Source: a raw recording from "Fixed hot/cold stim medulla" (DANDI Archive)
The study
Live larval zebrafish are imaged by two-photon microscopy while the water flowing past them is warmed and cooled, to ask how medulla neurons represent hot and cold stimuli.

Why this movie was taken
It is one of many planes recorded one after another, each during its own run of the same roughly 18 min temperature sequence; it was not picked for its content. Fish 72, 5 dpf, nac -/-; Elavl3-H2B:GCaMP6s; plane index 4, aimed at the medulla (hindbrain), possibly including neighbouring regions. Each small spot is a neuronal nucleus, brighter when its neuron is active. One grey panel, 171 frames, each a 6.3 s average (15 raw frames), 0-1068 s; 0.893 µm per pixel. Approximate temperatures: 24.8 °C at start; cools to 19.8 (31-80 s); warms to 24.7 (80-108 s), 29.7 (138-165 s) and 33.0 (197-227 s); drifts to 31.7 by 314 s; cools to 19.6 (314-417 s), 18.5 by 499 s; warms to 24.4 (499-545 s) and 31.2 (629-664 s); cools to 25.7 (734-814 s) and 19.2 (869-928 s); warms to 27.9 (971-1012 s); cools to 25.7 (1028-1053 s); warms to 28.6 at the end. Averaging hides fast events; speckle is photon noise; the focal plane may drift; no motion or bleaching correction; fixed contrast, orientation possibly rotated or mirrored.

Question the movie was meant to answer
Does the brightness of nuclei in this plane change with water temperature, and if so, which nuclei, where and when?

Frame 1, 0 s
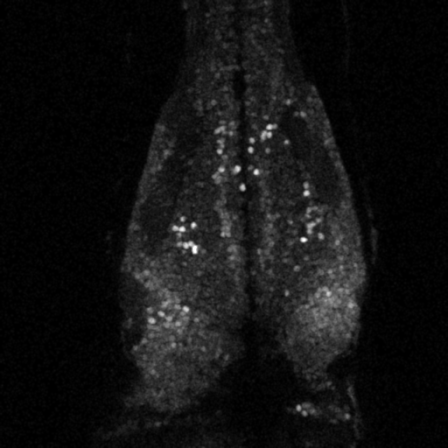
The hindbrain of a 5-day-old zebrafish is resting in water at about 24.8 °C, before any cooling, with most of its neurons dim and a small minority bright. The tissue narrows toward what is probably the spinal cord and widens toward the rostral hindbrain, where dense, diffusely bright lateral lobes are probably cerebellar. Two halves flank the dark midline. Because H2B holds GCaMP6s in nuclei, cell bodies show as spots, while the dark lateral bands are probably axon- and dendrite-rich neuropil.

From other work, trigeminal and other somatosensory neurons detect water temperature, and hindbrain circuits turn that input into signals for level or rate of change, which shape swimming. Spikes admit calcium, which reaches the nucleus and brightens the sensor over seconds, so these averages report sustained activity rather than single spikes.

Bright nuclei already form paired groups beside the midline and farther lateral, with others scattered in the rostral lobes. The rough bilateral symmetry suggests defined populations, perhaps tonically active at this temperature, but high sensor expression could look the same. Cooling and warming will test this: temperature-coding cells should change selectively and repeatably, whereas a uniform shift could reflect the sensor's own temperature dependence or focal drift.

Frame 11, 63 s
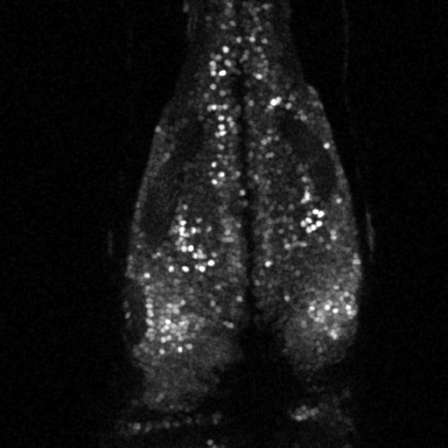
The cooling water is recruiting hindbrain neurons in stages, at selected sites on both sides. During the first half of the cooling ramp, nuclei brighten in the rostral lateral lobes, including a column along one outer edge, and a short row lights up beside an already bright lateral cluster. By 63 s, at roughly 21.5 °C if the ramp is even, many nuclei near the midline of the caudal hindbrain, toward the spinal cord, have also brightened, more on one side than the other.

Neighbouring cells stay dim, so the sensor's own temperature dependence cannot easily explain this. The lobes pull ahead from about 38-44 s, near 24 °C, and probably receive cold-driven sensory input, directly or through relays. The later caudal group could respond at a lower temperature or accompany swimming; return of warmth will help separate these.

The 0 s frame is a poor baseline: the pattern of nuclei had changed by 13 s, before cooling, probably through a focal shift. The lateral clusters, one a ring of nuclei around a dim centre and the other more elongated, were already bright by then, but they brighten further during cooling, the ring by about 30% between 13 and 63 s. They therefore also receive cold drive, on top of tonic activity or high expression.

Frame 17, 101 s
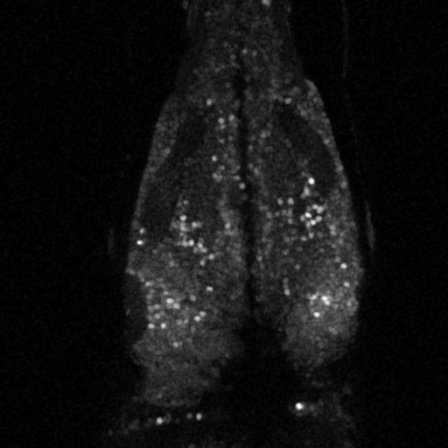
The cold-recruited population reaches its peak and then shuts down, but not all at once. Up to 69-75 s, as the water nears its coldest, recruitment spreads to the side that lagged: nuclei medial to its lateral cluster and in its rostral lobe brighten, making the response more bilateral. The nuclei nearest the spinal cord are already fading by 69-75 s, before warming starts, so their firing probably adapted or accompanied a bout of swimming rather than tracking cold level. Midline cells just rostral to them hold until the ramp ends.

The rostral lobes and medial rows hold until about 75 s, then lose most of their extra brightness by 88 s, when the water has warmed only to about 21 °C, and by 101 s (roughly 23.5 °C) few nuclei stay bright. At 57 s, still cooling and near 22 °C, the lobes were much brighter, so the direction of change matters as well as the level. This fits loss of cold drive followed by nuclear calcium clearance. The lateral clusters dim too.

A few nuclei become newly bright, including a pair on one lateral edge. They could be warming-responsive, but the changing pattern of nuclei from 82 s suggests a focal shift that may also exaggerate the dimming.

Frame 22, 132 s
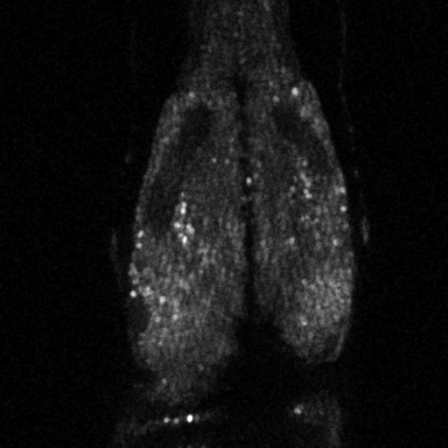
With the water back near 24.7 °C and steady after 108 s, the hindbrain is quiet and its cold response is over. Rostral-lobe nuclei and the rows medial to the lateral clusters look dimmer still between 101 and 119 s, but the focal plane is moving through the tissue over the same interval. At 101 s the lobes already had about the brightness of warm tissue at that depth, so this last dimming need not be a further loss of activity.

The elongated lateral cluster stays bright as a compact group, while its ring-shaped partner dims and thins. The elongated cluster could have a persistently active or highly expressing core, but the moving plane is the simpler reason for the asymmetry: the ring probably lies at a slightly different depth.

A midline nucleus brightens by 119 s, as do a few along the outer edge of one rostral lobe by 126 s. Warming or cold offset could drive them, but the tissue outline also changes, so new cells may simply have entered focus. At 132 s nuclei are smeared along the body axis: the head moved during that average, perhaps in a swim attempt, so this frame's dimming is unreliable.

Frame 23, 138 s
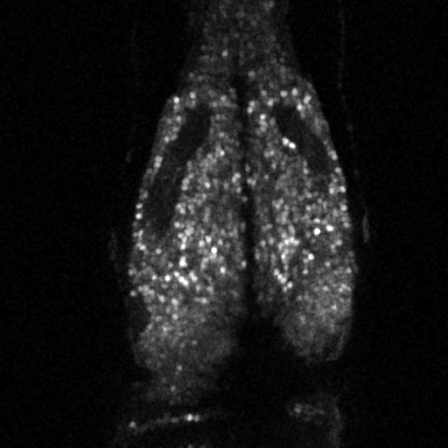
Neurons across much of the hindbrain appear to activate together, probably in a burst tied to the fish's movement rather than to temperature. Between 132 and 138 s, many nuclei brighten on both sides, from the caudal end to the rostral lobes, including the outer edges and the cells bordering the neuropil. The deepest parts of the rostral lobes change much less. Water was near 24.7 °C and only about to start warming, so heat is an unlikely trigger for so broad a jump. It follows the smeared frame, and a struggle could recruit motor, sensory-feedback and arousal neurons, with nuclear calcium outlasting the movement.

Part of the change is a new focal plane: the midline nucleus and one lateral row vanish, a bright pair appears beside the neuropil, and the neuropil bands sharpen. The lateral cluster I called persistently active can no longer be matched confidently. Rapid decay in this plane would support a burst; a lasting pattern would favour the shift.

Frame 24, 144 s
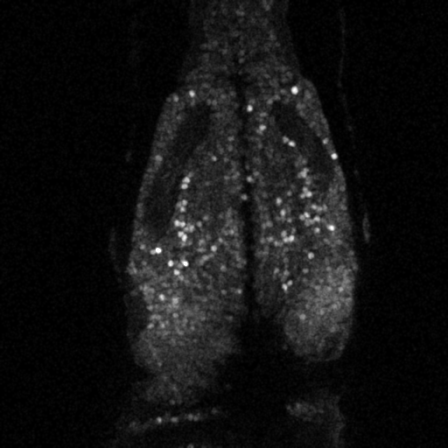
The widespread activity seen at 138 s does not last. Within one 6-s average, most nuclei along the outer edges, beside the midline and through the middle of the hindbrain fall to near background; the caudal midline loses about four fifths of its extra brightness, and the rostral lobes, which had risen less, also return to their earlier level. This favours a brief movement-linked burst over a lasting new pattern. The tissue sits at almost the same depth before and after the burst, so a change of focus is not needed to explain the drop.

The bright pair beside the neuropil stays in place, only dimmer. A midline nucleus and bright rows along the medial border of the neuropil now stand out on both sides, including both lateral clusters. They were probably masked by their active neighbours at 138 s, or briefly displaced, and mark persistently active or highly expressing cells.

Warming has just begun (about 26 °C if the ramp is even), so heat could contribute to these rows. Continued brightening as warming proceeds would strengthen that reading.

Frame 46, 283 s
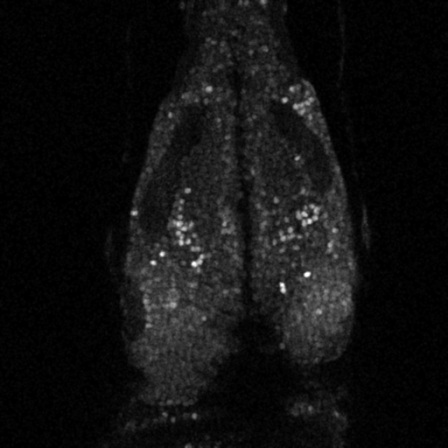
Strong heat triggers a brief, patterned activation of the hindbrain that the milder warming step did not. The rows beside the neuropil had dimmed by 170 s and stayed subdued at 188 s, near 29.7 °C. Between 207 and 214 s, at about 31-32 °C and with the tissue at nearly the same depth, nuclei switch on together along both neuropil bands, in a medial row on each side that runs rostrally, and toward the spinal cord.

The spinal-side cells peak at 214 s, fall by more than half at 220 s and are back near baseline by 226 s, while the rostral medial rows fade over about 10-25 s. This differs from the scattered midline and medial burst of 138 s. In this fish's separate runs at two other planes, neurons also switch on at 214 s, so heat is a likely trigger, acting directly or through swimming or arousal.

A smaller set outlasts the burst. The group beside the caudal end of one neuropil band is bright by 239 s and stays so at 283 s, near 32 °C. It is brighter than at matching focal depths in cooler water, which makes it the best candidate here for sustained heat coding. The lateral clusters are bright too, but they are also bright in cool water, so they say little about heat.

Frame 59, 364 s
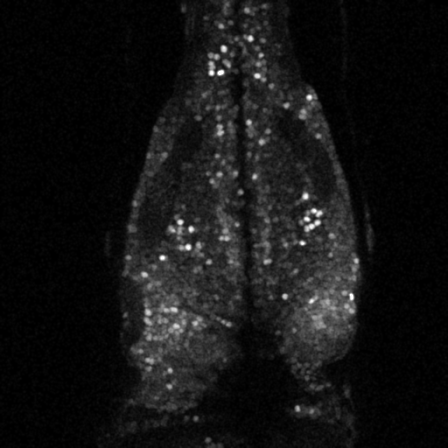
Cooling recruits the hindbrain again while the water is still warm, and this time the spinal-side neurons lead. They build up gradually from about 327 s (near 30 °C on an even ramp), are well above their earlier level by 346 s (28 °C) and strong on both sides by 364 s (about 26 °C). In the first cooling they joined only near 21.5 °C, so a fixed cold threshold cannot explain them; falling temperature or the drop from an adapted level fits better. Nuclei beside the midline follow.

In the rostral lobes distinct nuclei appear from 352 s, including bright columns in one lobe, but the lobes as a whole are less than 10% brighter than warm tissue at the same depth, so their recruitment is only starting. In the first cooling they led instead, from about 24 °C.

Before cooling, at 308 s, nuclei along both neuropil bands brighten and subside by 327 s, a brief return of the hot pattern of 214 s, probably a motor or arousal event in hot water. The group at the caudal end of one band holds to about 339 s and then dims as the water cools below 28 °C, as heat coding predicts. The ring-shaped lateral cluster stays bright through the change, so it does not share this coding; its elongated partner thins.

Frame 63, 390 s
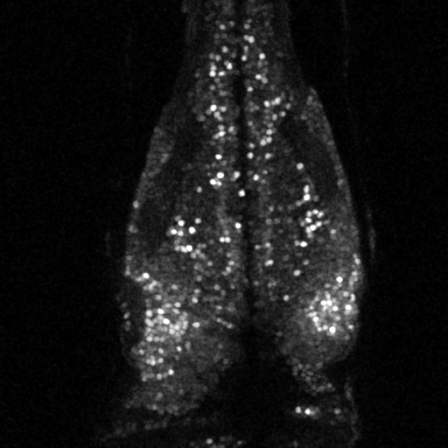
Continued cooling is recruiting more hindbrain neurons on both sides, now as a build-up rather than a burst. As the water falls from about 26 to 23 °C on an even ramp, the lagging rostral lobe goes from a diffuse glow to many distinct bright nuclei, while its partner intensifies. Medial nuclei between the spinal-side groups and lateral clusters brighten from 371 s, especially by 377-383 s, then mostly hold. The midline nucleus also strengthens.

Most landmarks stay in register, so real calcium rises explain this better than focal drift, and the steady growth favours sustained cold drive over one swim bout. The spinal-side groups were strong before the medial and lagging-lobe cells joined, which weakens my suggestion that caudal neurons need lower temperatures.

Some cells do the opposite: a nucleus rostral to one lateral cluster and several along the opposite outer edge fade by 377-383 s. They may be losing warm drive or being inhibited. The compact lateral cluster barely changes, while its partner fills in, consistent with cold-responsive neighbours.

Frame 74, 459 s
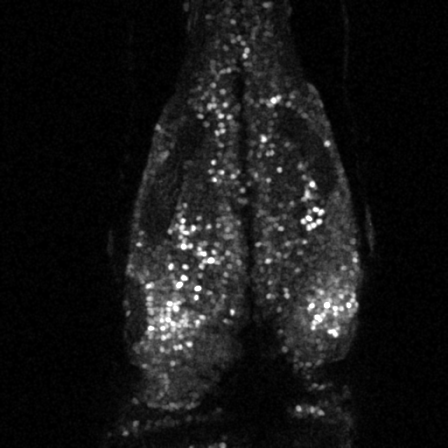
The cooling response peaks as the ramp ends, then splits into parts that fade and parts that persist, although the water stays cold. Up to 415 s (about 20 °C), spinal-side, medial and rostral-lobe nuclei brighten further on both sides. Once cooling slows to a drift near 19 °C, the spinal-side and many medial nuclei dim, from about 433 s and clearly by 446-459 s. They probably signal cooling itself or adapt to cold, since warming has not begun; this weakens my case at 390 s for sustained cold drive in the medial cells.

Both rostral lobes keep many bright nuclei, making them better candidates for reporting cold level, although one lobe's most rostral columns fade. The compact lateral cluster again barely changes.

By 459 s, nuclei between the other lateral cluster and its rostral lobe stand out on one side only. Late cold recruitment is possible, but the midline nucleus fades and the neuropil outlines change, so a tilting focal plane probably contributes, including to the spinal-side dimming.

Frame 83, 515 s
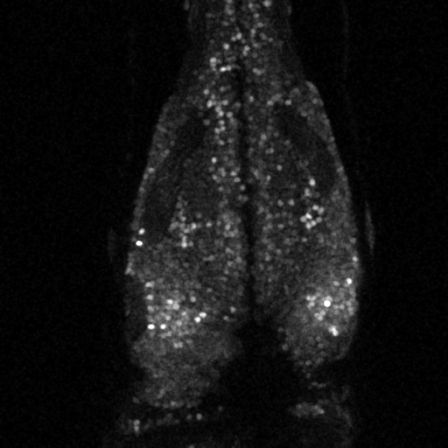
Rewarming is shutting off the rostral lobes' cold response. Their nuclei stay bright through 503 s, then dim on both sides, losing about half of their extra brightness by 515 s. Warming began at about 499 s, so on an even ramp the water is still only about 20.5 °C. Loss of drive as temperature rises, or inhibition by warming, fits better than the pure cold-level code I suggested at 459 s. Several lobe nuclei stay bright.

Before warming, spinal-side and caudal midline neurons became active again: they brighten at 490 s, peak around 496-503 s and partly fade by 515 s. A swim-related event is likely, since the water was only drifting colder.

Meanwhile the one-sided group between the elongated lateral cluster and its rostral lobe fades from about 490 s and is nearly gone by 515 s. The ring-shaped lateral cluster also dims before warming, so it is not constant; changed neuropil outlines suggest focal drift contributes by 515 s. A pair on one outer edge, bright since about 490 s, persists, but its onset precedes warming.

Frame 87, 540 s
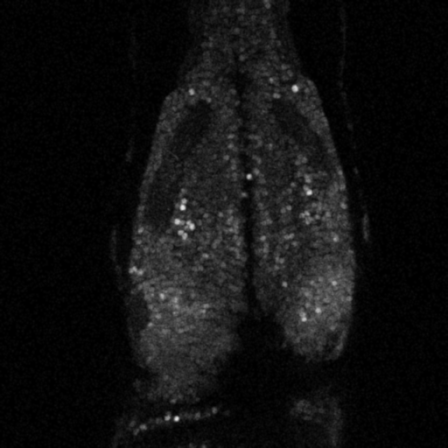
Warming continues to silence the cold-active hindbrain while a smaller set of neurons stands out briefly. The spinal-side and caudal midline nuclei, already fading, are mostly dim by 528 s, as expected after a swim-related event or loss of cold drive. The rostral lobes still have several bright nuclei at 521 s and lose most by 528-534 s, near 22-23 °C on an even ramp. The shut-off therefore takes tens of seconds, consistent with nuclear calcium clearance and graded loss of drive.

Against this decline, nuclei just medial to the ring-shaped lateral cluster brighten at 521 s and hold through 534 s, and others along the caudal outer edge on the same side join by 528-534 s. They are candidates for signalling warming or release from cold.

By 540 s most of both groups, the ring-shaped cluster and the opposite bright outer-edge pair fade together, while a midline nucleus appears and the elongated cluster stays bright. The altered neuropil outline shows that the plane has moved, as it also did when the water warmed at 101-126 s, so their offset is uncertain.

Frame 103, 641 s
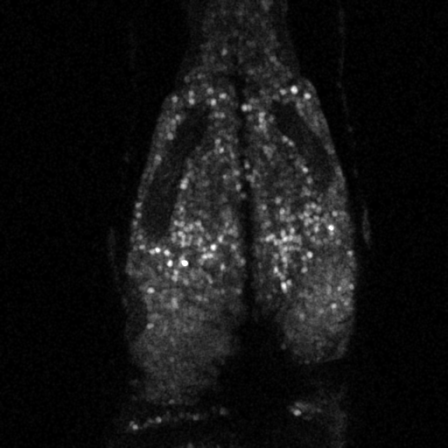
The fish probably moves again, and neurons across the hindbrain activate together after more than a minute of relative quiet. While the water drifts near 24.5-25.5 °C, the rostral lobes stay dim, as expected once cold drive is gone. The elongated lateral cluster stays bright through 622 s, whereas its ring-shaped partner is lost at about 547-578 s and returns by 603 s as the focal plane drifts back. A few nuclei rostral to the elongated cluster switch on by 578-591 s, and a trio near the opposite outer edge by 622 s, before the ramp: probably spontaneous activity or slight tilt.

At 635 s, a few seconds into warming, nuclei smear along the body axis and many already brighten. By 641 s, near 27 °C on an even ramp, they are bright bilaterally beside the midline, along the neuropil, on the outer edges and toward the spinal cord, with little change in the deep lobes. The same cells dominate as at 138 s, again straight after a smeared frame. Movement with its motor, sensory-feedback and arousal activity explains both.

Warming onset may have provoked this swim, but the same onset produced no such burst in this fish's runs at neighbouring planes, so the link is loose and direct heat drive is unlikely.

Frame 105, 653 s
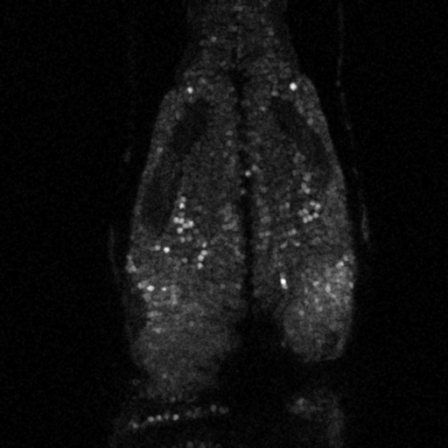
The broad activation collapses while the water is still warming, so most of these neurons are not reporting heat level. By 647 s, near 28 °C on an even ramp, nuclei along the outer edges, beside the midline and toward the spinal cord have fallen close to background. A group caudal to one rostral lobe fades more gradually, into 653 s (about 29 °C). As at 138-144 s, a brief movement-linked burst fits best.

Both lateral clusters and the midline nucleus stand out again at 647 s and the clusters hold to 653 s. Both clusters were already recognisable at 635 s, so their active neighbours, or a brief displacement, probably hid them at 641 s; they are not newly recruited.

A smaller set outlasts the burst. One nucleus near the caudal end of a neuropil band stays bright, and its opposite counterpart strengthens by 653 s. Lateral nuclei in both rostral lobes also brighten, especially on one side. These are candidates for warm responses, though a changing plane could reveal them too.

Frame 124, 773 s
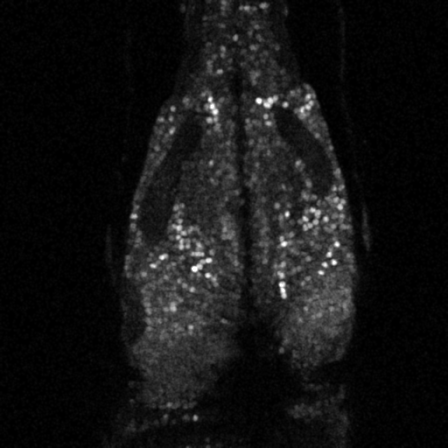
Heat switches the hindbrain on in a repeatable pattern, and a movement-linked burst follows as cooling begins. At 660 s, near 30.5 °C on an even ramp and with little change of depth, nuclei light up together along both neuropil bands, in medial rows on each side and toward the spinal cord, then fall back within one or two averages. These are largely the cells that switched on at 214 s, at nearly the same temperature, so a heat-triggered event is likely. Lateral nuclei in both rostral lobes are also bright at 666 s, as they were late in earlier warmings, and fade by 691 s.

At 710-735 s, near 31.5 °C, the neuropil-bordering rows brighten again, then dim by 754 s. The group at the caudal end of one band strengthens from 710 s and stays bright to 779 s, which supports sustained heat drive there.

At 767 s nuclei smear along the body axis, and at 773 s (about 28.5 °C) groups around both caudal neuropil ends, beside the midline and near the lateral clusters are bright bilaterally. After a smeared frame this is probably another swim attempt. The slower spinal-side rise could be a response to cooling. The rostral lobes remain mostly diffuse.

The ring-shaped lateral cluster, lost at 660-685 s, is only partly back at 697 s, again following the plane.

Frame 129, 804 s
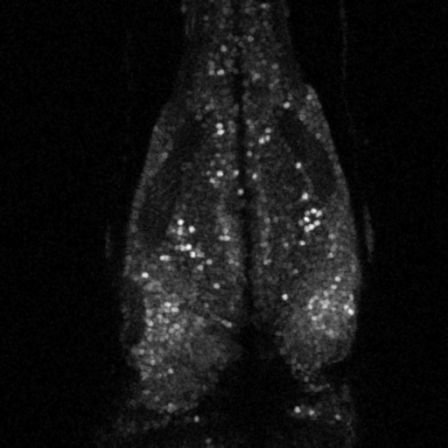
A brief burst ends, and the cooling response that remains is slower and weaker. Between 773 and 779 s, groups around the caudal neuropil ends, along one outer edge and near the lateral clusters drop sharply, although the water keeps cooling, as expected after a swim attempt.

The spinal-side cells follow a slower course: they strengthen to about 792 s, near 27 °C on an even ramp, and fade by 804-811 s while cooling continues. They led the cooling from heat at 327-364 s as well, so falling temperature or the drop from an adapted level probably drives them, with adaptation.

The rostral lobes then gain distinct nuclei, one gradually from about 785 s and its partner by 798 s, near 27 °C. That resembles 352-364 s, at a similar temperature and drop, so the response looks repeatable. It is small, about 5-10% above warm tissue at the same depth, because part of the apparent rise comes from the moving plane.

Nuclei beside the midline also strengthen from 785 to 804 s. Both lateral clusters persist, and the hot-active group at the caudal end of one neuropil band dims from about 785 s.

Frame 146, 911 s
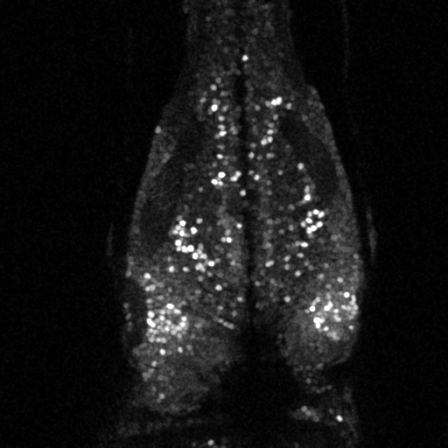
The hindbrain's cold response wanes while the water barely changes, then grows far stronger when fast cooling resumes. As the temperature drifts from 25.7 to about 24.5 °C from 814 s, many rostral-lobe nuclei fade by 823-848 s. Their modest response may adapt, but the focal plane moves over the same seconds and could account for much of the dimming, so adaptation is not established here.

Cooling restarts at about 869 s. The lobes brighten from about 873 s, near 24 °C, and climb steadily to 911 s, near 21 °C, when caudal midline and medial nuclei have joined strongly on both sides. The cells nearest the spinal cord lag well behind.

The lobes first stood out clearly near 24-25 °C in the two earlier large coolings too, whether those began at 25 or at 32 °C. That points to a cold-level component in the lobes, whereas the spinal-side cells joined at widely different temperatures. This ramp is both faster and colder than the last, so rate and level still cannot be fully separated.

The ring-shaped lateral cluster persists throughout, while its elongated partner thins and refills as the plane shifts near 854 s.

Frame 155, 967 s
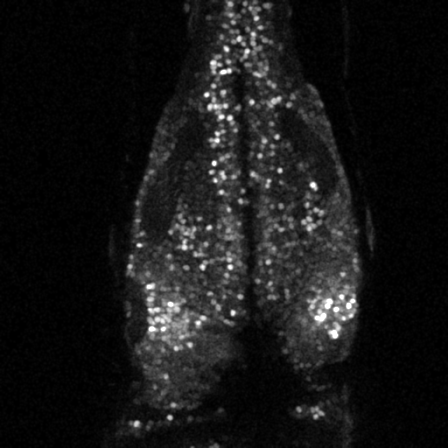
Recruitment spreads into the most caudal hindbrain, toward the spinal cord, after the cooling ramp ends. By 942 s, with the water probably holding near 19.2 °C, nuclei line both sides of the caudal midline. They multiply through 949-955 s and remain bright at 967 s, before warming. This weakens my 459 s suggestion that spinal-side cells mainly signal cooling itself: some may integrate prolonged cold or drive sustained motor output, as in the activity at 490-503 s. Landmarks mostly match until 955 s, so real calcium rises are likely, though a slow tilt could contribute at this end of the tissue.

Other cold-responsive cells diverge. The row medial to one lateral cluster dims from 942 s, probably adapting, while medial nuclei on the opposite side emerge. The rostral lobes stay active, supporting sustained cold drive there. By 967 s both lateral clusters weaken, but altered neuropil outlines and the changed midline-bordering groups indicate a focal shift, so that late loss is uncertain.

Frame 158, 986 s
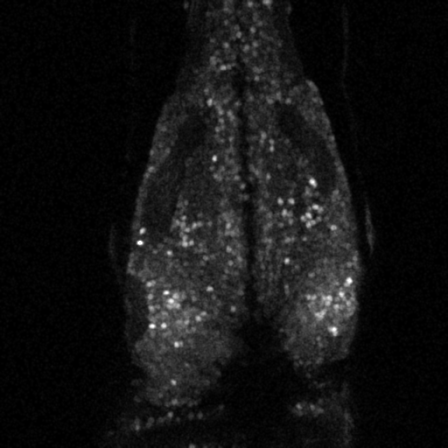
Warming is shutting off the cold-recruited hindbrain, with the rostral lobes and spinal-side groups declining together. Both begin to fade by 974 s, just after the ramp starts. By 980 s, when the water has risen only to about 19.6 °C, they have lost nearly half of their extra brightness, and by 986 s, near 21 °C, most nuclei are close to background while both lobes keep a few bright cells. At that temperature on the way down, near 911 s, the lobes were strongly active. Cold level alone therefore cannot set their activity: the start of warming probably removes or inhibits their drive, with nuclear calcium then clearing. Spinal-side cells stayed active until warming, which supports prolonged cold drive over a single swim bout.

Against this decline, four nuclei medial to the ring-shaped lateral cluster stand out at 986 s, mainly because they persist while neighbours fade, and an outer-edge pair on the opposite side brightens through 980-986 s. Similar groups appeared around the 101 s and 521 s warmings, so they may signal warming or release from cold. The medial nuclei also brightened at 873-880 s, as cooling began, and the plane was at a similar depth each time, so they may simply be in focus then.

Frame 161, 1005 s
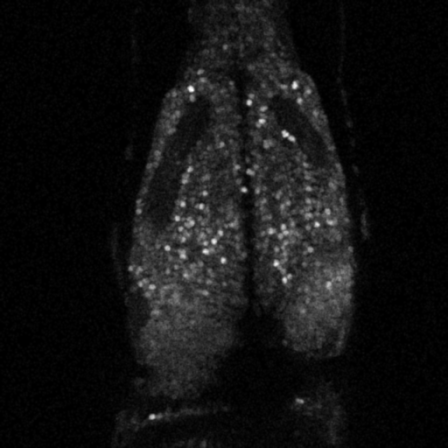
Rewarming first finishes silencing the cold-responsive rostral lobes, then a movement interrupts the sequence. By 993 s, near 22.5 °C, both lobes have returned to about the brightness of warm tissue at the same depth, so their cold drive is gone. Meanwhile the nuclei medial to the ring-shaped lateral cluster hold or strengthen, and a pair lateral to it brightens through 993-999 s, making these cells candidates for signalling warming or cold offset.

At 999 s nuclei smear along the body axis, as at 132 and 635 s, probably because the fish tried to swim, and broad activity has already begun. By 1005 s, near 26 °C, nuclei stand out on both sides, along the neuropil, at its caudal ends and through the medial hindbrain, but little in the lobes. The pattern shares many cells with 641 s, and the ring-shaped cluster can no longer be recognised, so the plane has moved too.

In this fish's runs at two other planes, smeared frames also appear at 993 s, so this steep rewarming seems to provoke movement repeatably. Movement then activates motor and arousal neurons; direct warm drive is not needed.

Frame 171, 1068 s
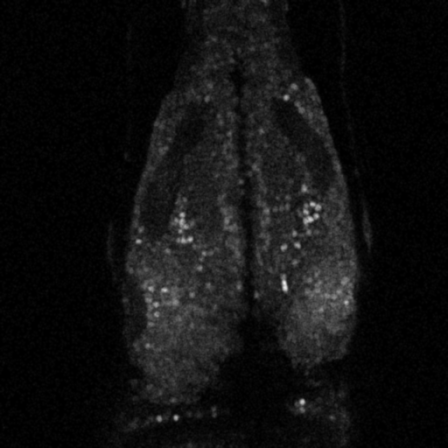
The burst subsides within one or two averages, and the hindbrain ends the run mostly quiet. By 1012-1018 s, most medial and neuropil-bordering nuclei have dimmed although the water has only just stopped warming near 27.9 °C, so they do not report heat level. The tissue stays at nearly the same depth as they fade, so this again fits a movement-linked event.

Cooling to 25.7 °C recruits little: a few nuclei emerge laterally in the rostral lobes by 1037-1049 s, but the lobes as a whole rise no more than the shifting plane can explain, and spinal-side cells stay quiet. A drop of about 2 °C that stays above 25 °C may be too small or too warm to drive them. Nor does 28 °C evoke the pattern seen above 30 °C.

The ring-shaped lateral cluster reappears by 1049 s as the neuropil outline changes back, supporting displacement rather than silencing at 1005 s, while its elongated partner was visible throughout. By 1068 s the partner dims and nuclei rostromedial to the ring brighten, but focus is still shifting.

Across the run, cold recruitment of the rostral lobes, joined by medial and spinal-side cells, is the most repeatable sustained response; brief activation of the neuropil-bordering rows above about 30 °C is the clearest response to heat.

